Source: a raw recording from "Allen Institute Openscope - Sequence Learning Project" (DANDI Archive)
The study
Head-fixed mice on a running wheel passively watch three 2 s greyscale natural movie clips (A, B, C) while two-photon imaging covers four visual cortical areas at two depths each. Random-order sessions come before and after training in the fixed order A-B-C. The project asks whether cortical neurons come to predict a learned sequence, and whether this is common to several areas.

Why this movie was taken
It is one excerpt of many, not chosen for what it shows, from a training session with no earlier one on record (repeats 55-65 of 500, 5 min in). Awake male mouse 690567, 141 days, Cux2-CreERT2;Camk2a-tTA;Ai93(TITL-GCaMP6f); posteromedial visual cortex (PM), 189 µm deep. GCaMP6f in upper-layer excitatory neurons brightens when a cell fires. Left: fluorescence, fixed contrast. Right: same field as dF/F against each pixel's median in this clip, black 0% to white +37%; decreases are not shown. Flickering speckle is noise. Pixels 1.21 µm; 142 frames, about 0.42 s apart (4 raw frames averaged), 0-59.32 s. Clips run back to back: C from -1.2 s, A 0.8, B 2.8, C 4.8, then the cycle repeats about every 6 s. Running speed (3 s means) is 5-48 cm/s until 57 s, then 0. Motion-corrected by the authors; smoothed; no bleaching correction.

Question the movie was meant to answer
Which cells change in brightness, when, and does this relate to clip identity, sequence position or running?

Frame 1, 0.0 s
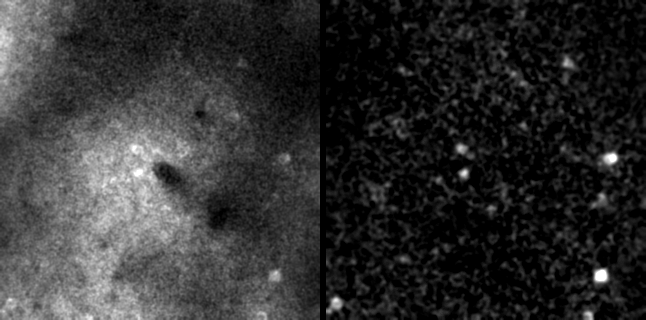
The tissue is upper-layer PM cortex, where Cux2-lineage excitatory neurons receive visual input from V1 and other areas, inputs from neighbouring cells, and signals tied to running and arousal. Spikes open voltage-gated calcium channels, and GCaMP6f brightens as it binds the calcium that enters. In other work its signal outlasts the spikes by some hundreds of milliseconds, so each soma reports its recent firing. Between the somata, unresolved dendrites and axons give a diffuse neuropil glow. The dark, elongated gaps near the middle are probably blood vessels, which lack indicator and shadow the tissue beneath them.

The experiment asks whether repeated A-B-C order makes these neurons respond to clip identity, to position in the sequence, or in anticipation of the next clip, and how far running accounts for their activity.

Clip C is now a little over halfway through and the mouse is running. Firing appears sparse: a handful of soma-sized spots exceed their own medians, including two neighbours beside the central vessel and two stronger cells farther across the field, while most of the tissue stays near baseline. These cells have probably fired recently, but one frame cannot say whether C, running or spontaneous activity drove them; recurrence at later C presentations would support a visual response.

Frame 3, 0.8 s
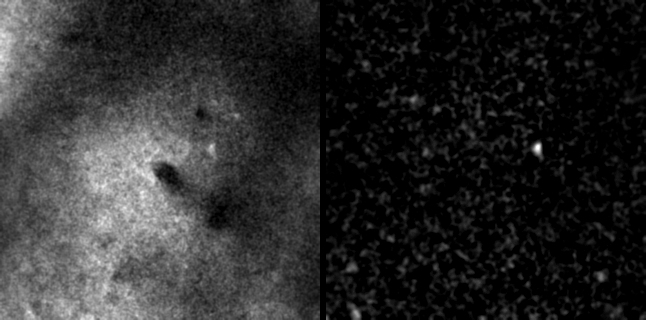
The set of active neurons turns over as clip C ends and A begins. The two neighbours beside the central vessel are back near baseline within 0.4 s, and one of the two stronger cells has mostly faded by then. The other stays bright at 0.4 s and drops sharply only by 0.8 s, so it probably fired later or longer. These falls fit spiking that has stopped or slowed while calcium is pumped out of the cytosol and GCaMP6f releases what it had bound.

Meanwhile a cell across the vessel from that pair starts to brighten at 0.4 s and is stronger at 0.8 s, when it is the clearest active cell. Its rise begins before A appears, so A cannot have started it. A late scene in C, anticipation of A, running or spontaneous firing could all explain it, and a single pass cannot separate them. The surrounding neuropil shows no matching surge, which argues against a strong field-wide arousal change here.

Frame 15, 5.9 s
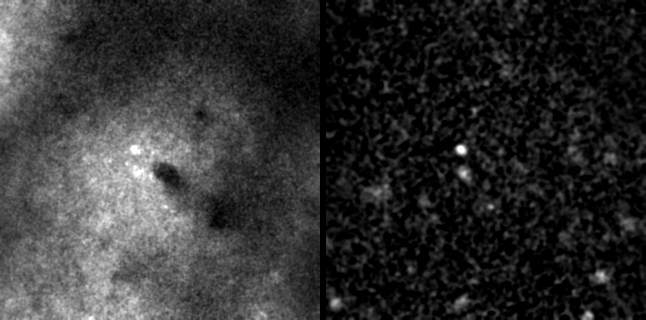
PM brings back part of its mid-C ensemble one cycle later, after small, mostly different groups of neurons have fired in A and B. At 5.9 s, about 1.1 s into C, the two neighbours beside the central vessel brighten again at the same places, to within about 2 µm, as at 0.0 s, so they are very probably the same cells. The strongest cell of 0.0 s and two others near the field's edge also return. The shared place and clip phase favour a scene in C as the drive over chance, although the balance has changed: the weaker neighbour at 0.0 s is now the brighter. Because order is fixed, clip identity and sequence position cannot be separated here.

Midway through A, several scattered cells are active. The strongest, near the field's edge, shows a bright rim around a darker centre, as expected when GCaMP6f stays out of the nucleus. It dims by 2.1 s and brightens again at 2.5 s, so it probably fired twice during A before falling silent by 3.4 s. Early B is almost silent, although the mouse is running, so running alone does not keep these cells firing. Other cells appear later in B and at C's onset.

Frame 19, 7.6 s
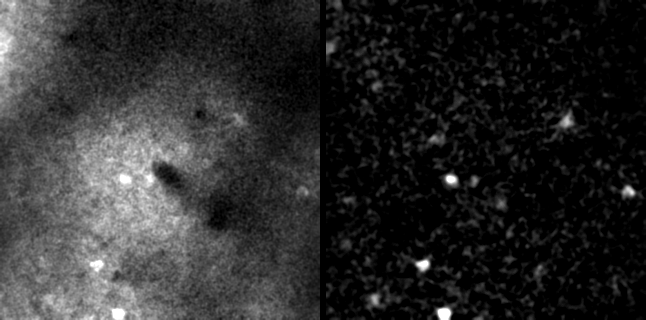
PM passes through another quiet spell around the C-to-A switch, then recruits much the same group of neurons in mid-A as one cycle earlier. Both neighbours beside the central vessel are near baseline by 6.3 s, a fast fall that fits brief firing followed by calcium clearance. Two cells toward one side are active then, and one of them was already bright at 5.9 s. Just before A, a different neuron stands alone; it is silent by 7.2 s. The cell noted across the vessel at the first C-to-A switch shows no return, which weakens the case for consistent anticipation of A.

At 7.2 s, 0.4 s into A, the population is nearly silent. By 7.6 s at least six scattered neurons have brightened, and five of them, including the rimmed edge cell and one beside the vessel, lie within about 4 µm of cells active at 1.7 s, 0.9 s into the previous A. A scene within A therefore probably recruited them; shared running or internal input would have had to strike the same cells at the same phase twice, and the neuropil shows no matching surge. The rimmed cell is weaker this time and others are stronger, so the group keeps its timing while its members vary in strength.

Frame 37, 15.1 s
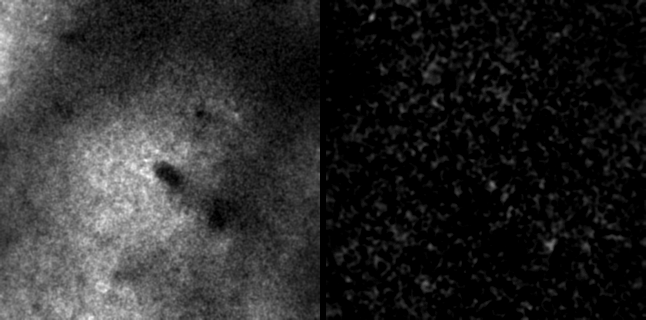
PM repeats only part of its response to A, with one reliable cell while most of the group drops out. At 13.5 s, about 0.7 s into A, the rimmed neuron at the field's edge fires again and is still bright at 13.9 s. It has now fired at the same place in all three A passes, between 0.7 and 1.1 s in, so a scene there probably drives it. The active neuron beside the vessel lies some 35 µm from the one that fired in the two earlier A passes and is a different cell, and the other strong members at 7.6 s are silent or nearly so. Participation thus varies from pass to pass.

The vessel-side neuron of the earlier A passes fires again 0.5 s into B at 9.3 s, so it is not exclusive to A. Other single cells appear at the A-to-B switch, in mid-B and just before C. At 11.8 s, 1.0 s into C, one of the two neighbours beside the vessel returns weakly without its partner, a third pass at this phase. Late C at 12.6 s is silent, and early B is nearly so at 15.1 s, although the mouse is still running.

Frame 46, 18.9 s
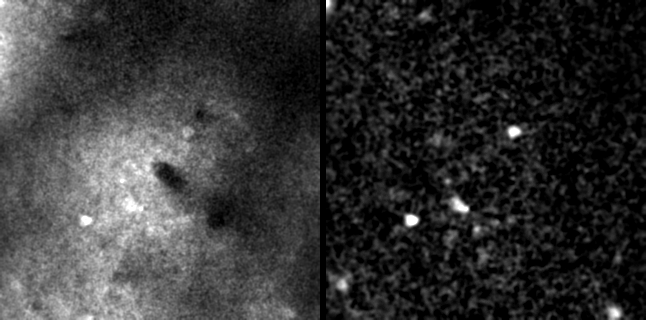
PM moves from sparse firing in B to a stronger, shifting ensemble in C. Two cells are weakly active in mid-to-late B; one, on the far side of the vessel, lies where a cell fired in the previous late B and stays active up to the switch. At 17.2 s, 0.4 s into C, a strong pair on opposite sides of the field appears, one of which also fired early in an earlier C. At 17.7 s, about 0.9 s into C, the neuron beside the central vessel fires at the same place as in all three earlier C passes, so a time-locked response to C becomes likely. Its former neighbour stays silent and is less reliable.

By 18.5 s that neuron has dimmed, while another has brightened strongly and stays bright at 18.9 s. An adjacent pair near the vessel then appears, and a cell across the vessel, faint at 18.5 s, becomes strong. It lies about 35 µm from the cell seen at the first C-to-A switch, so it is a different neuron and gives no support for repeated anticipation of A.

Late C was silent one cycle earlier, so the clip alone does not set this activity. A diffuse rise of about 3% suggests added shared input, though a small focus shift could mimic it.

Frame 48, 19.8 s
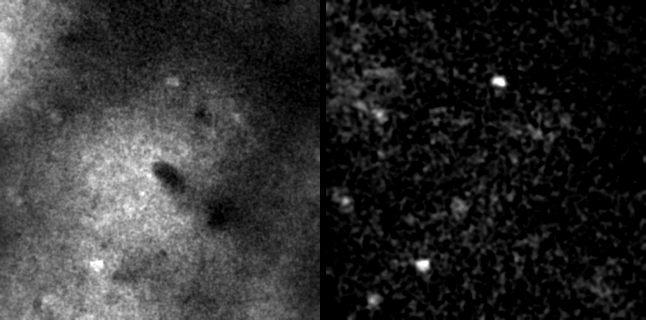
PM replaces its late-C ensemble with part of its familiar mid-A group during the first second of A. The cell across the vessel falls to baseline between 0.1 and 0.6 s into A, and the adjacent pair fades to a faint trace. Their firing has probably stopped, leaving calcium to clear. The strongest late-C neuron stays bright at 19.4 s but is gone at 19.8 s, so it probably kept firing across the switch; the clip change did not end all activity at once.

One weak cell has appeared by 19.4 s and persists. By 19.8 s, about 1.0 s into A, two strong new neurons and a few weaker ones are active. One of the strong cells matches a member of the A groups at 1.7 and 7.6 s, and several weaker ones also lie where cells fired in those passes, which supports drive by a scene within A. The other strong neuron is new, and the rimmed edge cell that fired in all three earlier A passes is silent, so membership still varies.

The diffuse rise at 18.9 s has largely subsided, so any shared input was brief; a small focus shift remains possible. The mouse is still running, so running alone does not explain the turnover.

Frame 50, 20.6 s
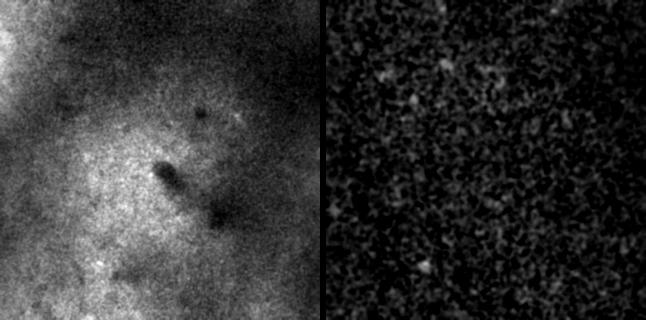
PM's mid-A ensemble shuts down quickly, leaving the population nearly quiet just before B. Of the two strong neurons active at 19.8 s, one is back near baseline by 20.2 s, along with the weaker cells. The other is still clearly active at 20.2 s and retains only a faint signal at 20.6 s. The first probably fired a brief burst; the second probably fired later or longer, or took in more calcium and so needed longer to clear it.

The activity is thus confined to a short part of A, fitting brief drive from a scene rather than sustained drive throughout the clip. The slower cell is the one that also took part at 1.7 and 7.6 s, and after 7.6 s it again stayed bright for about 0.8 s, so its longer firing in the second half of A is becoming a repeatable trait. Most of the other participants differ between passes.

A few faint spots in late A barely exceed noise, and no strong neuron anticipates B on this pass. The mouse is still running, so running alone does not sustain the ensemble.

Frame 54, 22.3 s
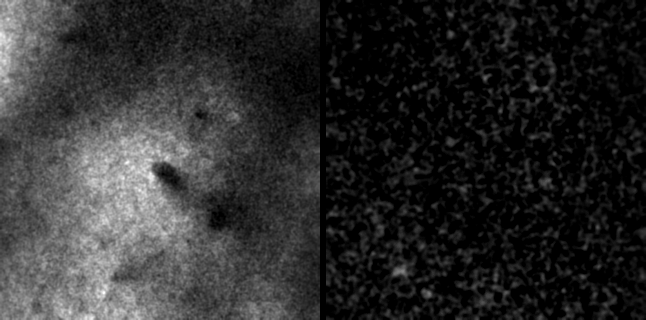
PM stays nearly quiet through the first 1.5 s of B, with neurons firing one or two at a time. At 0.2 s into B the last mid-A cell has lost its residual signal, and only one weak neuron, toward the side of the field, is detectable; it is still faintly active at 0.7 s. A different, stronger cell brightens at 0.7 s and is near baseline 0.4 s later, when another small spot appears elsewhere and also fades within a frame. These short signals fit one or a few spikes followed by rapid calcium clearance, though the weakest are close to noise. By 22.3 s just one faint cell, perhaps two, remains.

Early B was also almost silent on earlier passes, so this low activity is becoming one of the more repeatable features. Perhaps B's opening scenes drive few of these neurons, or adaptation after A limits them; the fixed order cannot separate the two. The mouse runs throughout, so running alone again fails to recruit a broad ensemble.

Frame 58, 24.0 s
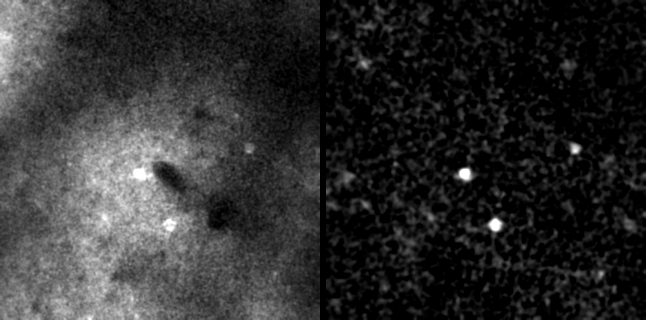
PM leaves its quiet spell in B as C begins, and several cells fire again at their earlier clip phases. At 22.7 s, just before the switch, a clear cell and a weaker one flash and are gone by the next frame. The clear one lies where a cell fired in late B at 10.5 and 16.0-16.8 s, so a late-B scene probably drives it, with anticipation of C still open. By 23.1 s, about 0.3 s into C, two other cells have brightened toward opposite sides of the field. Both are strong at 23.6 s and fading at 24.0 s. They match the pair that fired 0.4 s into the previous C, which favours drive by C's opening scene.

By 24.0 s, 1.2 s into C, a second pair dominates. The cell beside the central vessel, barely detectable at 23.6 s, is at the same place and phase as in all four earlier C passes, so it is very probably one neuron with a time-locked response to mid-C or to this position in the sequence. The other, farther below it, shows no earlier signal and is a new companion. The neuropil shows no matching surge, which argues against a broad arousal change.

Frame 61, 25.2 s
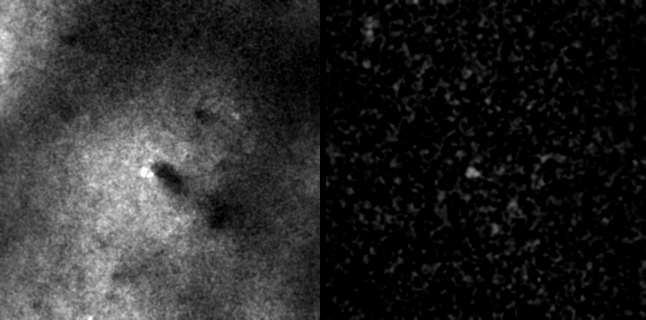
PM lets its mid-C ensemble go within one frame and enters A nearly silent, apart from a brief burst beside the central vessel. By 24.4 s, the vessel-side cell and the one below it have fallen to or near baseline, so their firing was brief. A few weaker cells are active at scattered sites then, and most have gone by 24.8 s.

At the switch to A, a strong signal appears beside the vessel, slightly closer to it than the cell active at 24.0 s. It is probably a neighbouring neuron rather than the same one firing again. It has largely faded by 25.2 s. Each frame averages about 0.4 s, so late C, anticipation and A's onset all remain possible. The faint tail along the vessel could be a process, or a small tissue shift at the vessel edge.

The quiet 0.4 s into A matches 7.2 s and fits sparse drive by A's opening scene, while running continues.

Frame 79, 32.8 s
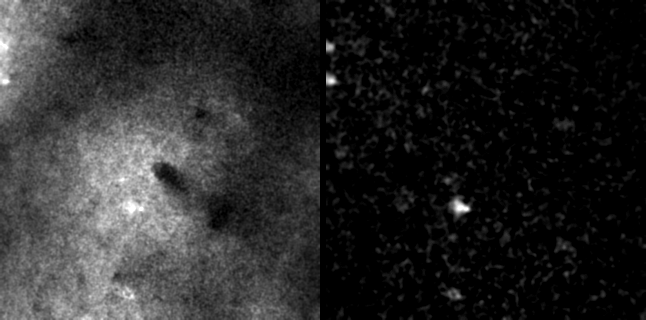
PM goes from near silence in late A to a livelier, shifting population in C and the next A. Only faint traces remain at 26.5 s, and at 27.8 s, 1.0 s into B, one neuron near the central vessel stands out among weak ones. At 28.6 s the late-B neuron fires strongly at its usual place and phase.

Just after C begins, at 29.0 s, two cells fire strongly on opposite sides of the field. They are not the pair that opened the two previous Cs, which is silent now, so C's opening can recruit a different set of cells. At 29.9 s, 1.0 s into C, the neuron beside the central vessel fires again, as in every C so far, and is fading at 30.3 s as a wider group becomes active. The active cell near the lower corner is a neighbour of a 29.0 s cell and lies where a cell fired in earlier mid-to-late Cs.

At 31.6 s, 0.8 s into A, two edge cells are strongest. One matches a member of the A groups at 1.7 and 7.6 s; the rimmed A cell returns weakly too. The other strong edge cell is still active at the A-to-B switch, when a bright central neuron joins it, so quiet there is not fixed. Running continues throughout and cannot alone explain this turnover.

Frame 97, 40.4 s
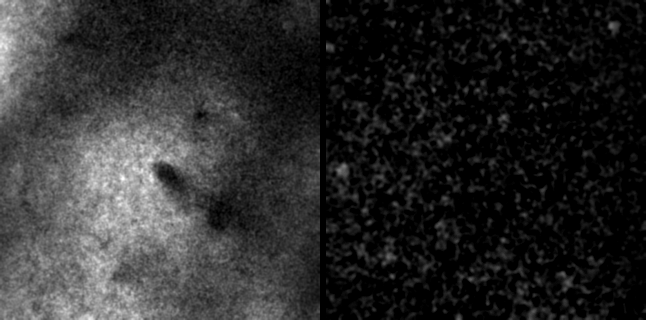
PM repeats its group-level rhythm, with several neurons recruited about a second into A and near silence early in B. In mid-B at 34.1 s, the central neuron from the A-to-B switch has gone quiet, and one of the two edge cells is brighter while its neighbour fades, so they fire independently. The late-B neuron fires at its usual phase at 34.5 s.

At 35.3 s, 0.5 s into C, the pair that opened the Cs at 17.2 and 23.1 s is back at the same places, joined by one of the two cells that replaced it in the last cycle. C's opening thus recruits recurring cells in changing combinations. The vessel-side mid-C cell follows at 35.8 s, and late C is nearly silent.

At 37.9 s, 1.1 s into A, at least six scattered cells are active, including two by the central vessel. At least two lie where cells fired in earlier As, but the group of 7.6 s is essentially absent and the rimmed A cell shows only a weak signal at 37.4 s. Mid-A timing is therefore more constant than its membership. By 39.1 s, 0.3 s into B, virtually all are at baseline. At 40.4 s only faint spots appear, one where that edge cell fired in the previous B. Running continues through both the quiet and the active moments.

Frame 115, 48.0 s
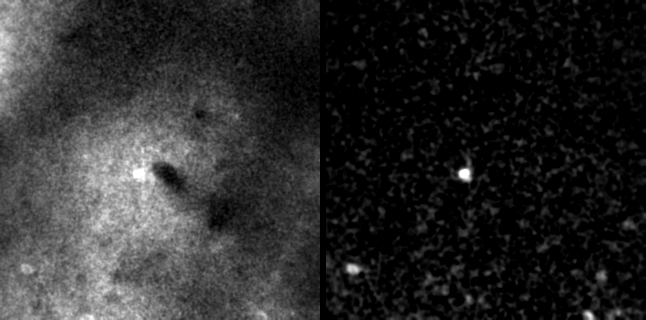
PM adds two more passes to the response locked to clip C. At 41.7 s, 0.9 s into C, the neuron beside the central vessel brightens; it peaks at 42.1 s and is back at baseline by 42.9 s. At 48.0 s, 1.2 s into the next C, it fires at the same spot, as it has in all nine C passes so far. A mid-C scene is its likely drive, though position in the sequence remains possible. Both peaks reach the top of the display range, so their sizes cannot be compared; the weaker signal at 41.7 s was only the rise. The short streak leaving the soma at 48.0 s may be a calcium-filled dendrite.

Its companions differ between the two passes, including a rimmed edge cell at 48.0 s, so the ensemble is not fixed. At 41.2 s one of the two early-C cells fires without its partner, and at 47.1 s a cell from the alternative opening group of 29.0 s fires. The rimmed A cell returns strongly at 43.8 s, 0.9 s into A, before late A falls almost silent at 44.2 s. A single cell fires early in B. At 46.7 s, just before C, the usual late-B neuron fires with another, as it had in most late Bs but not the last. Running continues through both silence and firing.

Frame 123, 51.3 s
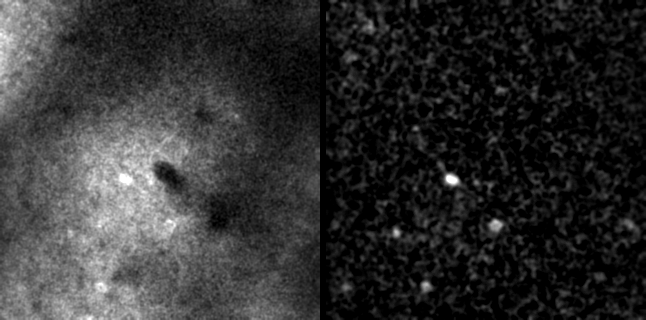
PM recruits only a small mid-A group on this pass, then a few strong cells in late A and a group early in B. The mid-C cell beside the vessel is almost back to baseline at 48.4 s, so its burst was brief, while another neuron near the lower corner, weak at 48.0 s, peaks only then, at the mid-to-late-C phase at which it has fired before. In A, just a few cells fire at 0.8 s, and they change by 1.3 s. Those at 0.8 s are known A cells: the strongest also fired at 1.7, 7.6 and 31.6 s, and two others at 19.8 s. The scene-locked response thus persists in a smaller form. At 50.5 s, late in A, two neighbouring neurons near the field's corner burst strongly.

By 51.3 s, 0.5 s into B, at least four cells are active. The strongest lies farther from the vessel than the mid-C cell and matches a neuron that fired in mid-A at 1.7 and 7.6 s and early in B at 9.3 s, so it is not tied to a single clip; thin streaks leaving it may be calcium-filled dendrites. A weaker member near the lower edge has fired early in several Bs, and also 0.4 s into this A. Early-B quiet is therefore not fixed. B's opening scene, internal input or chance could explain the group; running continues.

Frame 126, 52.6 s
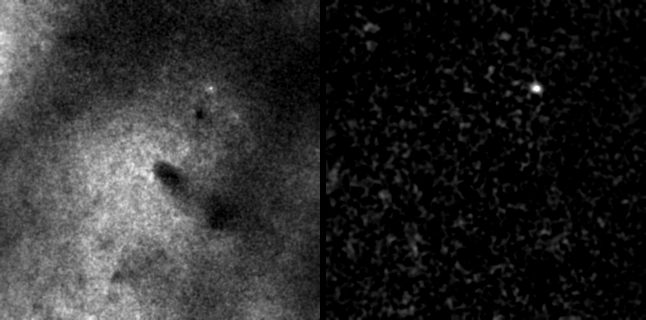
PM's early-B group falls silent almost at once, and the population stays nearly quiet until the late-B neuron fires just before C. By 51.7 s, 0.9 s into B, the strongest cell and one near the lower edge keep only faint traces, and the other members are at baseline, so their firing was brief and ended at nearly the same time. That shared ending fits transient common drive, perhaps from a scene early in B, although a small focus shift could exaggerate so synchronous a fall.

At 52.2 s hardly any cell exceeds the noise. At 52.6 s, 0.2 s before C, a neuron beside the smaller vessel brightens strongly from no visible signal, so it probably began a burst within that frame. It could not have been triggered by C. It lies at the same place as the cell active late in B at 10.5, 16.4, 22.7, 28.6, 34.5 and 46.7 s, so it is a repeatable response, present in most B passes. A late-B scene is the simplest drive, but anticipation of C would look the same while the order is fixed. Running continues through the silence.

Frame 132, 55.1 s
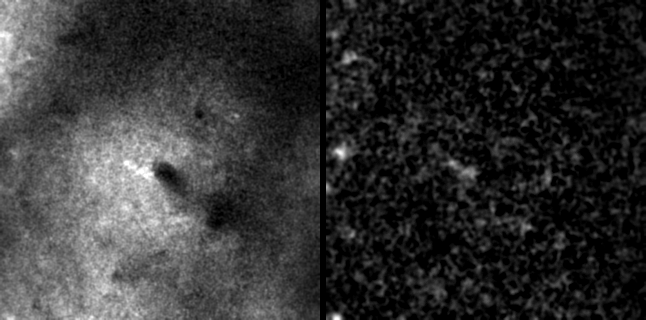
PM again recruits two groups during C, in a repeatable order. At 53.0 s, 0.2 s into C, the late-B neuron that fired before the switch is silent, while two others on opposite sides of the field burst near the lower edge. One soon dims; the other stays strong at 53.4 s and is gone by 53.9 s. They are the same pair that opened C at 29.0 s, and the pair of the 17.2, 23.1 and 35.3 s openings is silent. C's opening scene therefore seems to engage alternative groups, perhaps depending on gaze, running or internal state.

At 53.9 s, 1.1 s into C, the neuron beside the central vessel fires strongly with weaker companions, and remains bright at 54.3 s. This is its tenth C in a row, which makes chance very unlikely and leaves a mid-C scene or position in the sequence.

By 54.7 s its signal is weaker and joined by a streak. One part lies at the place of the neighbour that fired alone at earlier C-to-A switches, and the far end where another neuron fired alone in B at 27.8 s, so the streak is probably several cells. All fade by 55.1 s, 0.3 s into A, as other cells brighten toward the side. New texture near the edge suggests a focus shift may contribute.

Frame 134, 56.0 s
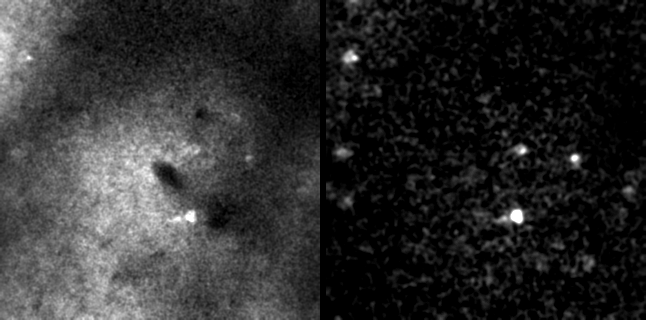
PM again recruits a scattered group in A, restoring the stronger group response that had shrunk in the previous A. At 55.5 s, 0.6 s into A, two known A cells fire: one near the lower edge that flashes only then, and, weakly, the rimmed cell at the field's side. At 56.0 s, 1.2 s into A, a neuron between the two vessel shadows is by far the strongest, and two more on the far side of the central vessel have become bright. One of these has fired at 1.1-1.3 s into several earlier As, at 13.9, 26.1 and 37.9 s, which favours a scene within A; the strongest cell has not been seen in A before, so the group again mixes regular and new members.

A weak signal at 55.5 s lies beside the strongest soma, where a short tail remains at 56.0 s. It may be that cell's dendrite or a neighbouring neuron that fired first.

Other cells keep separate timing: one toward the side fades by 56.0 s, and another there strengthens. The streak by the central vessel is gone. The mouse has slowed to about 5 cm/s, so brisk running is not needed for this recruitment, and the neuropil shows no matching surge.

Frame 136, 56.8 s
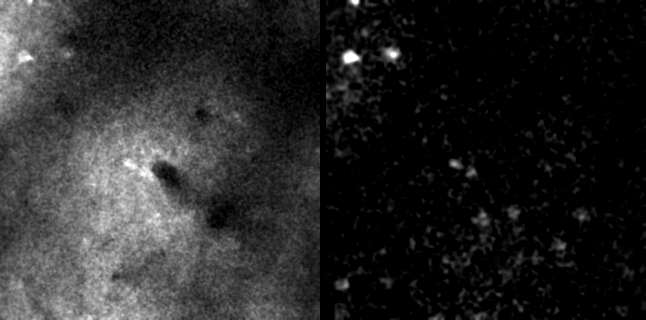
PM's mid-A ensemble winds down by the A-to-B switch, while a separate cluster near the field's corner becomes dominant. Of the two neurons beyond the central vessel, one is near baseline by 56.4 s and the other by 56.8 s. The strongest cell, between the vessel shadows, stays bright until 56.4 s, then keeps only a faint trace, so it probably stopped firing soon after, leaving calcium to clear. The tissue texture also changes, so a small focus shift may exaggerate its steep fall.

A cell on the near side of the central vessel brightens at 56.4 s. By 56.8 s it is weaker, with a second spot closer to the vessel. Each lies where a neuron has fired alone before, the first in B at 27.8 s and the second at earlier C-to-A switches, so they are probably two neighbouring cells.

The corner cell strengthens at 56.4 s and stays bright, so it probably keeps firing across the switch; a neighbour and another cell at the field's edge join it by 56.8 s. This corner cell also fired strongly late in the previous A. B has only just begun, so a late-A scene, anticipation or changing locomotion near the stop could drive them.

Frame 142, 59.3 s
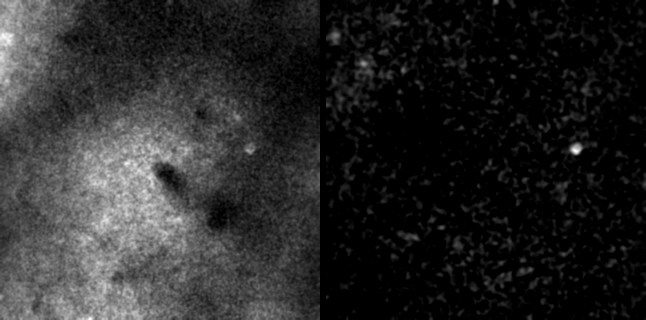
PM falls almost silent as the mouse stops running near 57 s, then a familiar early-C neuron fires. The two corner cells fade sharply by 57.2 s, 0.4 s into B. One now shows a rim around its indicator-free nucleus, and only traces remain at 57.6 s, fitting halted spiking and calcium clearance. Of the two spots by the central vessel, the one nearer the vessel outlasts the other, again suggesting two cells.

Other neurons fire briefly before no clear cell remains from 58.1 to 58.9 s. The late-B neuron also fails here. Stopping may have lowered arousal-linked drive, but B was also quiet during running and that neuron has skipped a B then too, so one stop cannot separate them.

At 59.3 s, about 0.5 s into C, the active neuron is the early-C cell that fired strongly at 17.2, 23.1, 35.3 and 41.2 s, and its usual partner brightens faintly. The early-C response therefore returns, and it does not require running. A weak signal at the same place 0.4 s into B shows at most a slight response outside C.

